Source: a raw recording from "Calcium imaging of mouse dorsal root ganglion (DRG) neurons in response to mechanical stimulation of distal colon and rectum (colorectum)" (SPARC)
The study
The authors image sensory neurons in DRGs still connected to the colorectum ex vivo, to characterise how colorectal afferents respond to mechanical and chemical stimuli and where their cell bodies lie in thoracolumbar and lumbosacral ganglia.

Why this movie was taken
It is one of many recordings, covering several ganglia and stimuli per mouse, and was not chosen for what it shows. It films the T13 DRG of a male mouse, 26.4 weeks, zymosan group (not explained in the record). VGLUT2 sensory neurons express GCaMP6f (brighter when calcium rises); only a small share of a ganglion's neurons serve the colon. The stimulus, read from the file name, is probably graded colorectal distension (15 to 60 mmHg steps); onset times are not recorded. Top: widefield fluorescence, reduced in size. Bottom: the same field, aligned, showing each spot's rise over baseline relative to its surroundings (black none, white 4%), lightly smoothed; it hides field-wide changes, and focus shifts, movement or debris can light it up. Rings or crescents during tissue shifts are probably dust. 175 frames, about 35 s (timed from this mouse's other recordings), one kept in 12, so brief events can be missed. Scale unknown.

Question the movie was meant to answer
Do any neurons in this ganglion change calcium during the recording, and if so, where and when?

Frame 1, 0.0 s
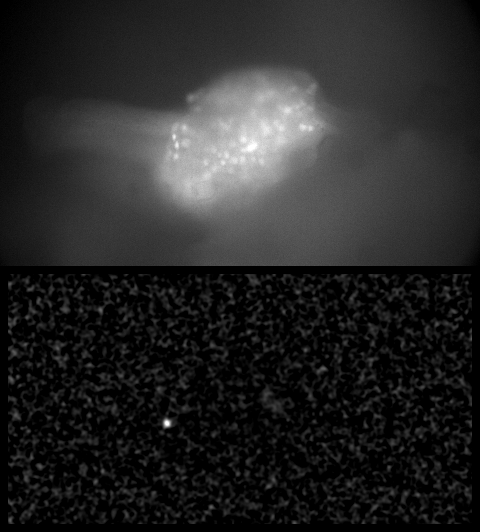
The dorsal root ganglion holds the cell bodies of sensory neurons, each with an axon that splits toward a peripheral target and the spinal cord. T13 neurons mostly serve body wall, muscle and viscera, and only a few reach the colorectum. Stretch of the gut wall opens mechanically gated channels in the endings; the resulting spikes travel up the axon, and when they invade the soma, voltage-gated calcium channels open and GCaMP6f brightens. Graded distension, if that is the stimulus here, would test which neurons respond and at what pressure.

Here the ganglion sits on a broad nerve or root trunk, with many VGLUT2 somata visible as bright dots over a diffuse glow from deeper cells. Their differing brightness reflects GCaMP expression, depth and resting calcium as well as activity, so it does not identify responders.

One soma-sized spot, at the ganglion's margin where the trunk joins and beside a short row of bright somata, is already well above its baseline. It is probably a neuron with raised calcium, either firing spontaneously or already driven by a stimulus whose onset we do not know. Its compact, isolated shape argues against a tissue shift, though debris remains possible. A faint, diffuse patch over the central somata is too weak to call, and no other neuron stands out.

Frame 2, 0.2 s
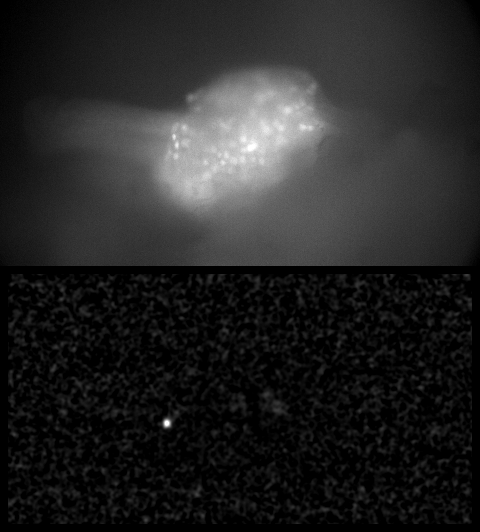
The marginal neuron still holds its calcium above baseline. The spot beside the row of bright somata, where the trunk meets the ganglion, stays compact, in the same place and about as strong as before. Persistence at one position makes camera noise very unlikely and fits a soma with raised calcium, although a stationary speck could look the same. Two tenths of a second is too short to tell continued firing from the slow tail of an earlier burst, because calcium and GCaMP6f signals in sensory somata usually take longer than this to fall. A clear decline or a second rise would be better evidence of activity.

The diffuse patch over the central somata also persists, so it is probably not pure noise. It remains faint and has no cell-like outline, so it could be out-of-focus activity or a small tissue shift. No other neuron has clearly joined, so there is no sign yet of a stimulus recruiting a group of afferents.

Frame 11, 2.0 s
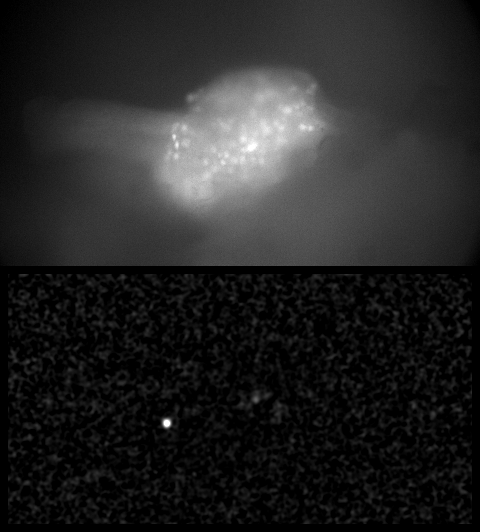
The marginal neuron is not losing its calcium signal but gaining. Over nearly two seconds its spot stays in place and its fluorescence, read without the display's 4% ceiling, climbs from about 7% to about 10% over baseline, mostly within the first second. This fits a soma in which calcium entry still exceeds clearance by pumps and mitochondria, so continued spiking is now more likely than the fading tail of an earlier burst. A speck drifting into focus could also brighten, but nothing else in the ganglion sharpens with it.

Among the central somata, a small, more compact patch rises from about 1.4 s and reaches about 1.4% by 2.0 s, beside the earlier diffuse one. It may be a second neuron starting to respond, but it is faint, with an irregular, streaky surround that a slight tissue shift could also produce. It needs to strengthen in place before being called a responder. No wider group of neurons has joined, so nothing here marks a stimulus onset.

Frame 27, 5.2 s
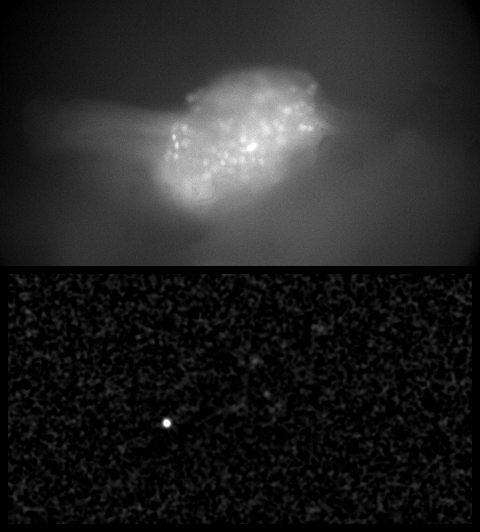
The marginal neuron's calcium climbs to a broad maximum and starts to ease. Beneath the saturated display its fluorescence rises from about 10% to nearly 14% over baseline at 3.6 to 4.0 s, then falls to about 10% by 5.2 s, in the same soma-sized place beside the row of bright somata. One brief earlier burst is now a poor explanation. Repeated spiking at a rate that rises and then slackens fits better, because GCaMP6f tracks changes in spike rate in mouse DRG somata (PMC6513768). The tissue moves slightly near the end, so part of the late fall could be displacement.

The central patch I raised as a possible second responder dims after 2.2 s, then brightens again in the same place, more strongly than before, peaking at 3.4 s before fading by about 4.8 s. Two rises about a second apart at one soma-sized site, with the tissue nearly still, favour a weakly active neuron over movement or noise, though at under 2% it stays tentative. By 5.2 s a few fainter spots appear elsewhere, one of them just outside the ganglion's edge, where no neuron is expected. No group of afferents has been recruited.

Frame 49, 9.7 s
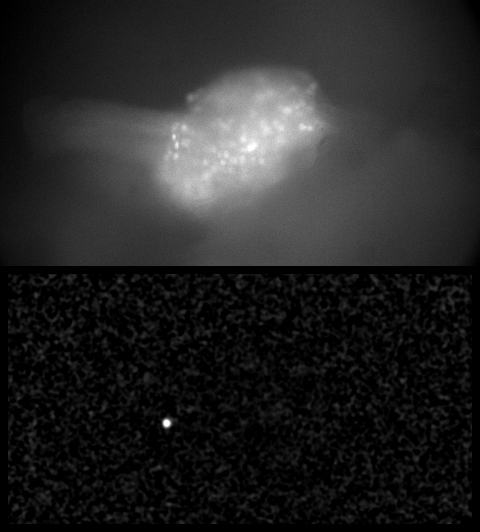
The marginal neuron holds its calcium high for nearly ten seconds, but not steadily. Its fluorescence sags from about 11% to about 8% over baseline by 8 s, then recovers to more than 11% by 9 s, changes that the clipped display hides. Entry and clearance therefore shift in balance, as they would if spiking slowed and picked up again. The bright area is as wide as neighbouring somata, far too wide for one faulty camera pixel, and a dim cell-like bump stands there in the raw fluorescence. A fixed speck is also a poor fit, because the signal wanders while the tissue stays nearly still. I would call it a probable active neuron, with no stimulus to tie it to.

The central site brightens a third time, briefly, peaking near 6.0 s in the same position as at 2 and 3.4 s, which supports a weakly active soma there. Another small spot, near the bright somata at the ganglion's far end, peaks at 6.6 s. A brief transient is possible, but it is at the ganglion's margin and only about 1%. No group of afferents is recruited, so a stimulus onset cannot be placed here.

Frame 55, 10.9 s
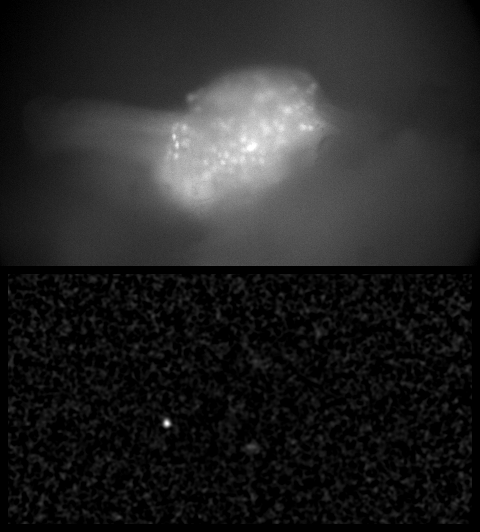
The marginal neuron begins to lose calcium while another site begins to gain it. From about 10.3 s the marginal spot's fluorescence falls from near 11% to about 6% over baseline, without moving, so clearance by pumps and mitochondria now exceeds entry and spiking has probably slowed or stopped. The ganglion hardly shifts during this second, so displacement is a weak explanation for the fall.

At the same time a faint patch, slightly wider than a soma, emerges on the ganglion's flank below the central somata, reaching about 1% by 10.9 s. A neuron beginning to spike could brighten this quickly, because GCaMP6f follows calcium entry within a fraction of a second, and the soft outline would suit a cell below the focal plane. Weaker smudges appear at almost the same time near the opposite flank and far corner, so a small focus change is possible. Continued growth in one place would favour a neuron. One site rising as another falls is not recruitment, and no stimulus onset can be placed here.

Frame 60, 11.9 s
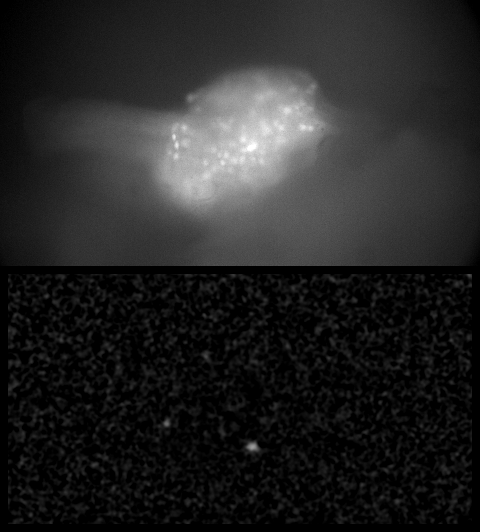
Another neuron is probably raising its calcium on the ganglion's flank below the central somata. Its patch strengthens in place to about 2.3% by 11.7 s and gathers into a soma-sized spot. That makes movement less likely than I judged before. A build-up over more than a second fits repeated spikes adding calcium faster than pumps remove it, and the slightly wide, uneven outline suits a deep or out-of-focus cell.

The marginal spot falls step by step from clipped to faint without moving, from about 6% to 3% over baseline in the second. A neuron whose firing has stopped or slowed would dim like this as calcium is cleared, so this decay supports a real soma. Surface detail changes slightly in the raw ganglion only near the end, too late to explain the fall.

A third, fainter spot appears at the ganglion's upper edge on the trunk side from about 11.1 s and stays near 1%, too weak to call. The opposite timing of the two stronger sites argues against a shared drive. A few separate candidates are not group recruitment, and the stimulus onset remains unknown.

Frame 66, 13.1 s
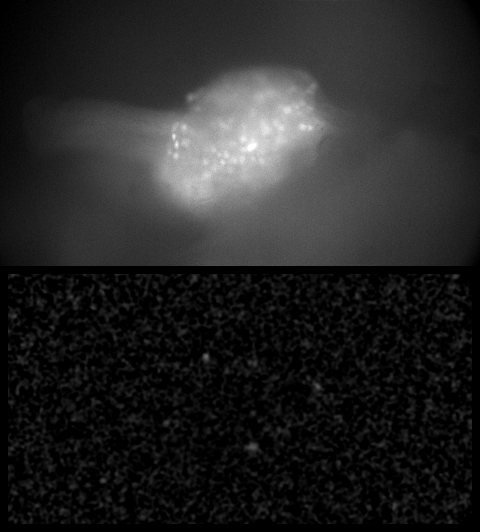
The flank neuron, if that is what it is, has passed its peak and is now clearing calcium. Its spot dims from about 2.3% to 1.2% without moving and is still present at 13.1 s. A rise over about a second followed by a slower fall fits a short burst of spikes, after which pumps and mitochondria lower calcium and GCaMP6f dims. The marginal spot continues down almost to background, so its fall from high calcium has taken nearly three seconds, a plausible clearance time for a soma.

The small spot at the ganglion's upper edge on the trunk side holds near 1%, then strengthens in place from about 12.9 s. It could be another neuron starting to spike. A weak signal rises with it at the far end, beside the bright somata, where a spot also showed at 6.6 s and where a dark surface mark in the raw ganglion changes. The tissue does move slightly at this moment, so movement or refocusing could explain part of these new edge signals. Staggered, weak changes like these do not show group recruitment or place a stimulus onset.

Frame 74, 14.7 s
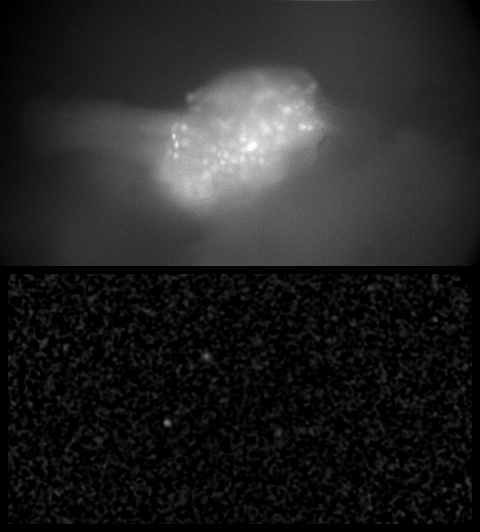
The marginal neuron takes up calcium again. After staying near background its spot reappears at about 14.5 s and is clear by 14.7 s, in its old place. A neuron that resumed spiking would let calcium in and brighten this fast, and this is the second rise I said would be better evidence of activity. It comes during a slow, smooth drift of the tissue with no jump at the moment of return, so a speck uncovered by a shift is less likely than renewed firing.

The flank signal sinks below 1% by about 13.9 s, consistent with nearly completed calcium clearance. At the far end, a compact spot peaks around 13.3 to 13.7 s and is gone by 14.5 s, and the upper-edge spot reaches its own maximum of about 1.8% at 13.3 s before easing slowly. Their near-matching peaks could mean two neurons briefly driven together, but both lie on the margin, where a slight refocusing changes brightness most. A faint diffuse patch on the flank stays too weak to call. No group of afferents is recruited.

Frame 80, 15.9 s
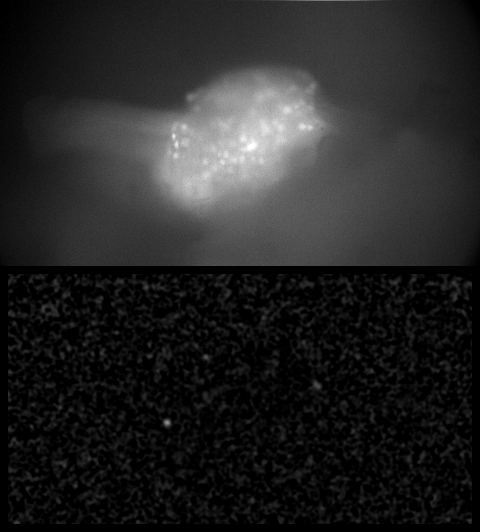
The marginal neuron keeps its renewed signal, brightening to about 15.5 s and then easing. Calcium entry had resumed and is now again being overtaken by clearance. This second bout is much weaker than the first, about 4% over baseline in the raw fluorescence against about 14% at 4 s, so it probably carried fewer spikes.

The upper-edge spot weakens after 14.7 s but settles near 1% rather than vanishing, with a slight rise by 15.9 s. Sparse firing or slow clearance could hold it there. The faint flank patch is lost by about 15.7 s without ever forming a clear cell.

At the far end, near the bright somata, a small spot rises from about 15.1 s to about 1% at 15.9 s, in the same position as the spots at 6.6 and 13.5 s. A return to one site fits a weakly active soma, but it sits at the ganglion's margin, where raw surface detail also changes, so movement remains a real alternative. It rises while the marginal spot is still bright, so the two do not simply alternate. No group of afferents is recruited.

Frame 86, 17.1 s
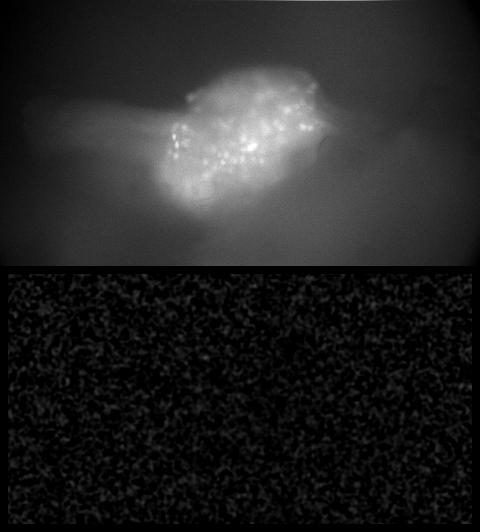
The ganglion falls almost silent as the marginal neuron clears its second calcium load. Its spot fades step by step from 15.9 s, is faint by 16.5 s and is barely above background at 17.1 s, without moving. The fall is smooth and lasts more than a second, which suits pumps and mitochondria working after spiking stops. GCaMP6f can follow such changes, since in mouse DRG somata it resolves single spikes up to about 4 Hz (PMC6513768). A brief displacement of the tissue at 16.3 s is over in one frame and leaves no step in the decline.

The far-end spot fades between about 16.1 and 16.9 s without growing further. It was weak and close to the changing surface, so it remains only a possible soma.

The upper-edge spot outlasts both, wavering near 1% in place until 16.9 s and weakening by 17.1 s. Its persistence at one site keeps a weakly active soma possible, though its changes are little more than flicker. No group of afferents is recruited, and no stimulus onset can be placed.

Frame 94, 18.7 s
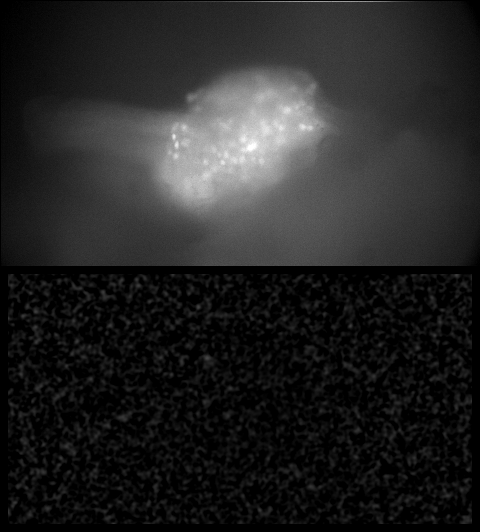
The ganglion stays essentially silent: no soma shows a calcium rise that stands clearly above the background flicker. The marginal spot loses its last faint trace by about 17.9 s and does not return, so the neuron there has probably finished its second bout and is not spiking enough to lift calcium detectably. Its signal is gone before the tissue shifts slightly at 18.5 s, so that shift did not remove it.

At the upper edge on the trunk side, a faint smudge shows again at 18.7 s, where the earlier spot wavered. A weakly active soma could let in a little calcium there, but the smudge is barely brighter than its surroundings and follows the small shift closely, so I would not call it a response yet. The flank and far-end candidates stay absent. If distension is under way, it is recruiting no detectable group of afferents here.

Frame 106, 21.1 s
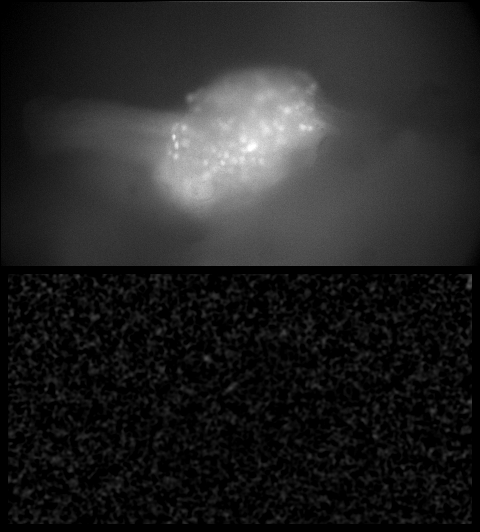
Two sites on the ganglion's margin brighten and fade together, as they did near 13.5 s. The upper-edge spot strengthens from 18.7 s, peaks at about 2% near 19.5 s and is down to about 1% by 21.1 s, so the smudge I dismissed at 18.7 s was the start of a real change. A far-end spot beside the bright somata appears faintly at 18.9 s, is clear from 19.3 to 20.5 s and is faint by 21.1 s. Both sit in the places where they rose before.

Two neurons firing briefly together, before pumps clear the calcium, could do this, whether from one stimulus or by chance. The tissue shifts by a small step just as they rise, and both lie on the edge, where refocusing changes brightness most. But it then stays at its new position while both spots fade, so one simple displacement does not explain the whole course. A short focus change affecting both edges remains possible. A thin streak among the central somata at 21.1 s looks more like movement than a cell.

The marginal spot beside the trunk stays silent, and no wider group is recruited.

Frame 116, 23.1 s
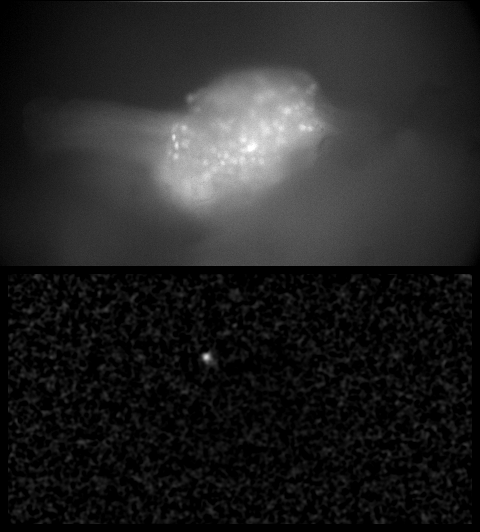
The neuron at the ganglion's upper edge, if that is what it is, is now taking up calcium more strongly than at any earlier point. Its spot is faintest at about 21.5 s, then brightens in the same place through 23.1 s, when its core nears the 4% display limit. A climb lasting over a second fits repeated spikes, each adding calcium through voltage-gated channels before pumps and mitochondria clear the last load.

This time it rises alone, without the far-end site, and the tissue holds its position while it climbs, so a shared tissue movement is a poor explanation. The same site also brightens in another recording of this ganglion. Repeated rises at one soma-sized site make it a good candidate for an active neuron, though a cell on the edge moving into focus could also brighten gradually.

The trunk-side marginal spot stays silent. One active cell could be firing spontaneously, so this does not mark distension onset.

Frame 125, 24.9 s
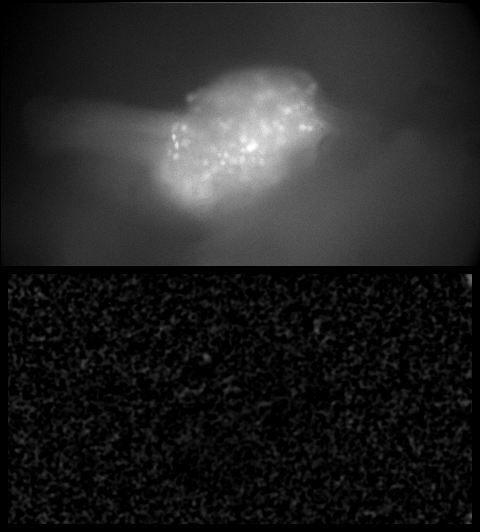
The upper-edge neuron, if it is one, has stopped taking up calcium faster than it clears it. Its spot holds near its peak to about 23.3 s, halves by 24.1 s, then lingers at a little over 1% in the same place through 24.9 s. A fast fall with a slower tail fits spiking that stops or slows, with pumps and mitochondria removing most of the load and a little residual calcium or sparse firing left over. The climb took about a second and a half, and the fall is still unfinished after nearly two, which is the faster-up, slower-down shape expected of a calcium transient in a soma. The tissue shifts slightly at 23.3 s, just as the fall begins, so part of the first drop could be displacement, but a shift alone would not leave a slowly fading tail.

By 24.9 s, weak streaks over the central somata and a far-end smudge appear as the raw field shifts more clearly, so these are probably movement. The trunk-side marginal spot stays silent, and no group of afferents is recruited.

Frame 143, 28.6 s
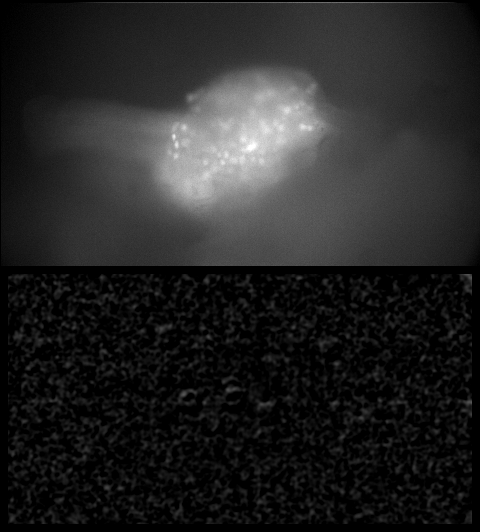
Two things overlap here: displaced dust, and probably a brief calcium rise in one central neuron. The weak streaks at 24.9 s sharpen into separate arcs and partial rings by 25.5 to 26.1 s and persist to 28.6 s. A filling soma should brighten as a compact spot, whereas these have dark centres and bright rims facing much the same way. They appear as the tissue makes its largest shift of the recording so far, and dust fixed in the light path would look like this once the frames were realigned. The central streak at 21.1 s was probably an early sign of the same thing.

One compact spot beside the central bright somata rises from 25.9 s, peaks at about 2% at 26.4 to 26.6 s and fades by about 27.4 s. It lies close to a dust arc, but the tissue keeps its position while the spot comes and goes, and it is the same soma-sized site that brightened at 2.2, 3.4 and 6.0 s. The same site also rises strongly in a separate shear recording of this ganglion. A short burst of spikes in one neuron is therefore the better reading.

The upper-edge signal fades smoothly and is gone by 26.0 s, consistent with finished clearance, and the trunk-side marginal spot stays absent. No group of afferents is recruited.

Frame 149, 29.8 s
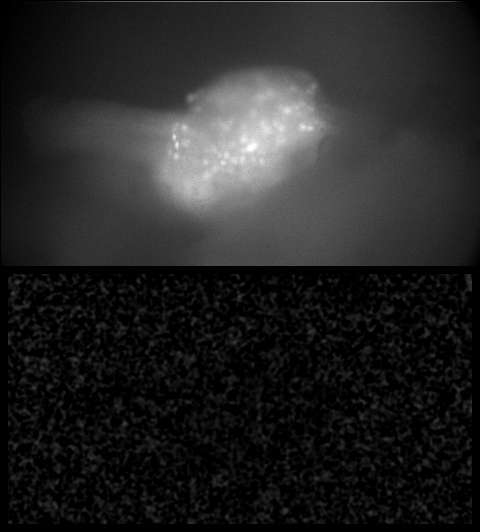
The ganglion returns to quiet, with no soma taking up enough calcium to stand out from the background. The partial rings over and beside the central somata weaken, are still faintly present at 29.6 s, and are essentially gone together by 29.8 s. Separate neurons clearing calcium would be unlikely to finish in the same fraction of a second, since each would have its own calcium load and pump rate. The shared ending fits tissue settling back towards its earlier position, which supports the dust-and-displacement reading. A similar weak arc, visible around 28.8 to 29.0 s above the trunk and outside the ganglion where no somata are expected, points the same way.

With that disturbance gone, the trunk-side, upper-edge, flank and far-end sites are all silent. If distension is being applied, it is driving no detectable afferents here, although weak, deep or very brief firing could be missed.

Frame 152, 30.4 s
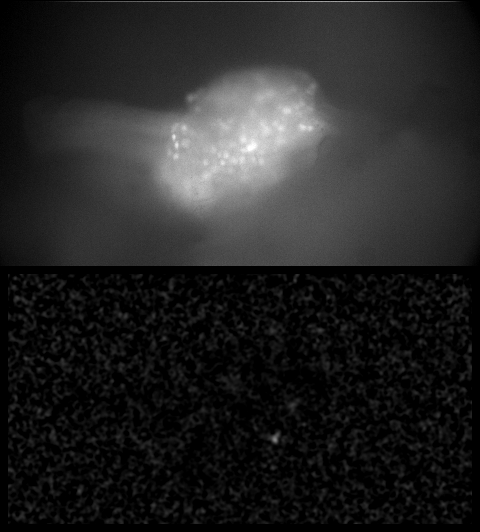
A neuron on the ganglion's flank below the central somata is starting to take up calcium. Nothing stands out there until a spot appears at 30.2 s at about 1%, then strengthens in the same place to 1.8% by 30.4 s while the rest of the ganglion stays near background. A soma invaded by a few spikes could brighten this quickly, since calcium enters through voltage-gated channels within milliseconds and GCaMP6f follows over tens to hundreds of milliseconds. The spot lies on the same flank as the candidate of 10.9 to 13.1 s but four to five soma widths away, toward the far end, so it is a different source, not that cell firing again. The same site brightens in a separate shear recording of this ganglion, which favours a cell.

It is still well below the 4% limit, small and uneven in outline, and two fainter, diffuse patches appear over the somata at 30.4 s, so a new slight shift is a possible contributor. Continued growth followed by a slower fall would strengthen the case. The earlier margin sites stay silent, and no group of afferents is recruited.

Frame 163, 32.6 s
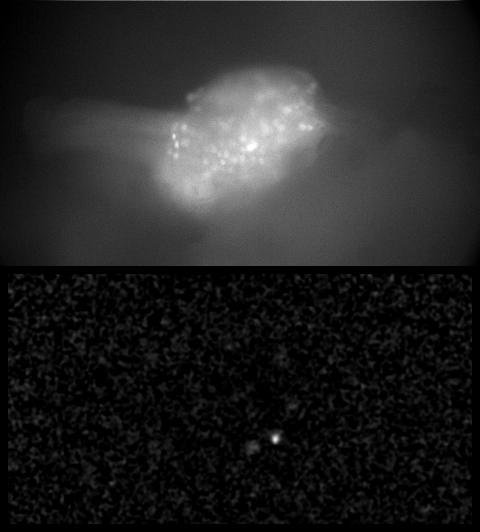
A neuron on the ganglion's flank is probably taking up calcium in two steps. Its spot brightens to 30.8 s, dims by about a third by 31.4 s without disappearing, then climbs through 32.6 s, when its compact, soma-sized core nears the 4% limit. Two groups of spikes could do this: pumps clear part of the first calcium load, then renewed entry builds on what remains. A small tissue shift at about 31.0 s could deepen the dip, but the second climb comes with the tissue steady. Growth in one place, without the arcs of 25 to 29 s, favours a cell.

A broader, dimmer patch appears beside it from about 32.2 s and reaches about 1% by 32.6 s. It lies where the flank candidate of 10.9 to 13.1 s rose and fell, with the same wide, soft outline, so it is probably that deeper, blurred neuron becoming active again. Two neighbouring cells active together would fit rising distension, but that is a guess. A faint patch nearer the far-end somata also returns during the second climb, so a small focus change could contribute. The flank spot's fall is still needed as a test, and the earlier margin sites stay silent.

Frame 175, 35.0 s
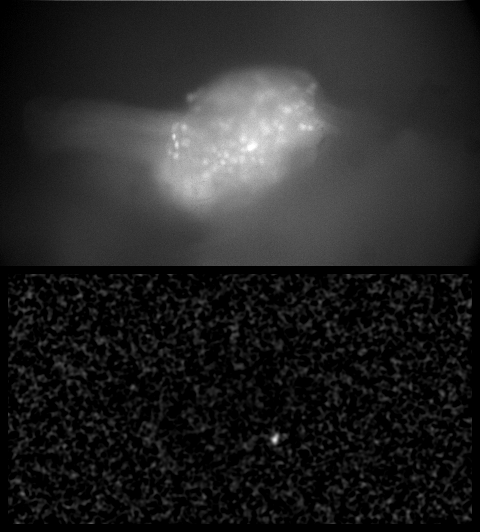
The late flank neuron keeps its calcium raised to the end of the recording, though not on a flat plateau. Its spot stays compact and in place, peaks at about 3.5% near 32.8 s, sags to about 2.4% at 34.2 s and recovers to about 3.1% by 35.0 s. Partial clearance followed by renewed entry would do this, so it probably fires in repeated groups of spikes, each starting before the last load has been removed. The tissue keeps its position through the sag and recovery, which makes a shift an unlikely cause.

The broader patch beside it, at the site of the 10.9 to 13.1 s candidate, peaks at about 1.3% near 33.2 s and fades gradually, almost lost by 35.0 s. A slow decline in place fits calcium clearance in a deeper cell. The faint patch toward the far-end somata also fades. Because the compact spot recovers while its neighbours fade, one shared focus change does not explain them. The coarser background at 35.0 s is probably noise.

The recording ends before the compact spot returns to baseline, so its full decay is missing. Two neighbouring flank sites overlap, but no larger group is recruited and no stimulus onset is identifiable.

